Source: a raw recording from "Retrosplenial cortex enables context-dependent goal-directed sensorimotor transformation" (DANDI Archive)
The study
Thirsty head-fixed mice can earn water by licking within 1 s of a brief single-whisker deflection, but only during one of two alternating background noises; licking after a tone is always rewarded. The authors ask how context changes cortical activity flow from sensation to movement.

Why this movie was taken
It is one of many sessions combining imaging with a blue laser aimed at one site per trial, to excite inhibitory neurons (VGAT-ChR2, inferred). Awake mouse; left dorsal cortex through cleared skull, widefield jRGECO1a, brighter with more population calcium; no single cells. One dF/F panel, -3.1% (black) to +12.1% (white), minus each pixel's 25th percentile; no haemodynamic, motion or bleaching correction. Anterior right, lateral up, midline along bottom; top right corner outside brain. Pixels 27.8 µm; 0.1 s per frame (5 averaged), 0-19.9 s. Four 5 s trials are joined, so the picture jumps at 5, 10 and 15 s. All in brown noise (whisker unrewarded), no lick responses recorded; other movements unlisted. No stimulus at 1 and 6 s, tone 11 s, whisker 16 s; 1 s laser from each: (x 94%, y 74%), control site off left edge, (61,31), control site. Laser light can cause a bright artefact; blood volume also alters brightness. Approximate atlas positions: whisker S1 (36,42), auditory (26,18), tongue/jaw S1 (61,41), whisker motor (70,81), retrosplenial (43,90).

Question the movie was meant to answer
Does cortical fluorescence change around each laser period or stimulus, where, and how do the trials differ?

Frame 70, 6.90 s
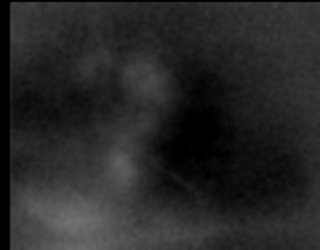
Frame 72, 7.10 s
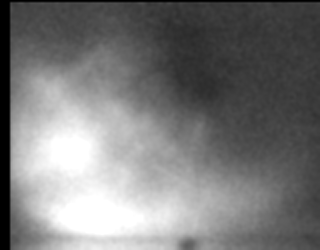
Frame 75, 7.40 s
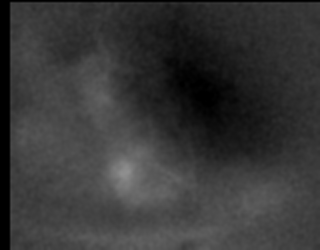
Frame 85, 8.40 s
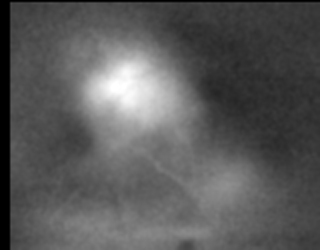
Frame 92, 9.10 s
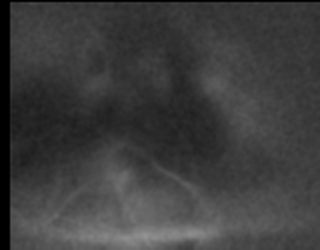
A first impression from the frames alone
Whisker S1 and its frontal partner go dark together as two separate spots. Seen in frames: at 7.9 s two discrete round low patches lie at whisker S1 and near whisker motor cortex, 0.9 s after the control-site laser, with cortex between them less affected. The pair therefore looks coupled in its losses as well as its bursts. Similarly, an oblique low band at 2.8, 4.5 and 7.4 s resembles the tongue/jaw to lateral frontal network that is bright at 3.4, 14.9 and 18.7 s. Inference: whole networks may be withdrawn from as units through lost mutual excitation or shared thalamic drive; losses shaped like functional networks are harder to blame on uniform motion or blood alone.

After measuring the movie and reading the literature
Whisker touch and movement areas dim together
In 20 seconds of imaging from one awake mouse, the whisker touch area and its distant partner in the front of the cortex dimmed together as two separate spots, most clearly in one half-second episode, at the same places where they brighten together; five other recordings did not show equally clear dark pairs.

What speaks against a general finding comes first: separate raw dark pairs like that at 7.9 s occur in 0 of 5 other movies, and in the main movie only one run (frames 79-83) and frame 193 are clean. Haemodynamic correction, whisker video and spikes are not available, so cause is untested.

The pair at 7.9 s is nevertheless real. Two minima of about -2% sit over barrel and medial frontal cortex, with raised cortex between and behind, against 0.2% disk noise. The frontal spot is where this mouse's cortex co-brightens with S1: the best-correlated frontal point is x74%, y70-72% in both halves of the S1 range. A joint burst follows 0.5 s later.

More broadly, 5 of 13 raw S1 minima come with a frontal minimum, but two are partly wide-field and one belongs to the same episode as frame 80. Graded coupling in low frames is better supported: partial r 0.60 (p=0.0005), 0.43 without the main episode, positive contrast correlation in 4 of 4 trials, and the top six of 280 distant sites all at the frontal spot. Minimum and maximum maps mirror each other without trial 2 (r about -0.7), yet frame 80 matches the reversed maximum map only moderately and the other trials' minimum map hardly at all. The oblique band mirrors in maps, but its raw correlation is no higher than in tdTomato.

Post-burst decay is not sufficient: coupling remains after removing 0.5 s of history, and 2 of 5 dips follow an S1 rise above 4% at the trough site. Blood may contribute and would have network shape; S1's one-frame recoveries of up to 10% are too fast for it, against 0.78% in one tdTomato mouse. Movement is visible during the main episode but does not track the sites overall. The same-mouse no-laser movie shows joint low contrast in 10 frames, yet partial r is 0.22 (p=0.09); other calcium movies give -0.50, 0.10 and -0.18.

I therefore narrow the reading to this: in one clip from PB187, a coupled S1-frontal pair has troughs as well as peaks. Withdrawal through lost excitation is plausible, because wS1 inactivation silences wM1 (PMC5196025), but is inferred; dimming frontal axons could look the same. The source reports wS1-wM1/2 spontaneous correlations, and mirror-image co-deactivation is known from fMRI (PMC3913885; PMC12948315). What is left as new is a single-clip imaging example, so interest is low.

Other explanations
1. Haemodynamic dimming with network shape (about 15% as main cause; likely contributes). For: 563 nm excitation, no correction applied to this clip; blood follows activity, so network shape does not exclude it, contrary to the first reader. Against: S1 falls within 0.2-0.3 s and rises up to 10.3% in one 0.1 s frame, whereas tdTomato changes at most 0.78%. That control is one other mouse, and the fast rise tests the recovery rather than the fall.
2. Motion or focus (about 8%). Vessel ghosts accompany the main episode (template 0.31-0.44 at frames 79-83), so the clearest example is not motion-free. Against: template r with the sites is 0.05 and 0.03, and -0.12 at frame 193.
3. Chance overlap of independent local or wide-field dips (about 7%). For: 0 of 5 movies repeat it; two of five paired minima are partly wide-field. Against: partial r p=0.0005 and site specificity.
4. Baseline/display as sole cause (<5%): sets what is called dark, cannot pair two sites.
5. Laser after-effect (<5%): control site off the brain; frame 80 is 0.9 s after it and 193 is 2.2 s after; not formally testable in one clip.
6. A separate network pause (novel case) is not distinguished from the trough. The frontal/S1 slope is steeper low (0.68) than high (0.35), but S1 clips at +12.1% and calcium has a floor, so this does not decide it.

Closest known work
Nearest: PMC5196025 (opened): wS1 inactivation hyperpolarizes and lowers firing of wM1; wS1 stimulation gives wM1 excitation, inhibition, rebound. Same pair and direction; evoked, electrophysiology. Left as new: only a spontaneous imaging example in one clip.
PMC3913885 (opened): human fMRI co-activation and co-deactivation maps, averages around peaks and troughs, often alike with reversed sign. Same concept; species, method, timescale differ.
PMC12948315 (opened): mouse fMRI CAPs with mirror anti-CAPs. Same concept; slow blood signal, larger networks.
PMC5648115 (opened): awake GCaMP6 functional connectivity up to 4 Hz; troughs not separated in passages read.
PMC12119086 (opened): haemodynamic occlusion comparable to sensor signals; bears on rival 1.
PMC13313688 (source, opened in part): wS1-wM1/2 spontaneous correlations.

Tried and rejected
Post-burst decay as sufficient cause: narrowed, since coupling remains after removing 0.5 s history and only 2 of 5 dips clearly follow a burst at the site. Single-episode fluke for the graded coupling: not supported (4 of 4 trials positive; r 0.43 without frames 71-92). Single-episode status of the strict dark pair: stands. Vessel template as general cause: r 0.05 and 0.03. Band-pass r in other4 and other6: not used as proof, S1-mid r is -0.77 and -0.74. Oblique end-to-end r: not evidence, tdTomato 0.97. Generality to PB188: not supported. Searches found no direct match for spontaneous S1-M1 co-dimming in mouse widefield; not proof of absence.
Could processing produce it? Trial joining: frame 51 is a trial start, but 79-83 and 193 are inside trials. Five-frame averaging hides lags below 0.1 s and softens speed, but cannot pair two sites. The 25th-percentile offset is constant per pixel, so it cannot create correlation in time, but it makes 'dark' mean below usual, not silent. Surround subtraction can exaggerate dark pairs, so raw minima and raw partial r are given. A widefield view sums depth and scattered light and cannot separate axons from cell bodies: wS1 axons in frontal cortex could dim without frontal cells pausing.

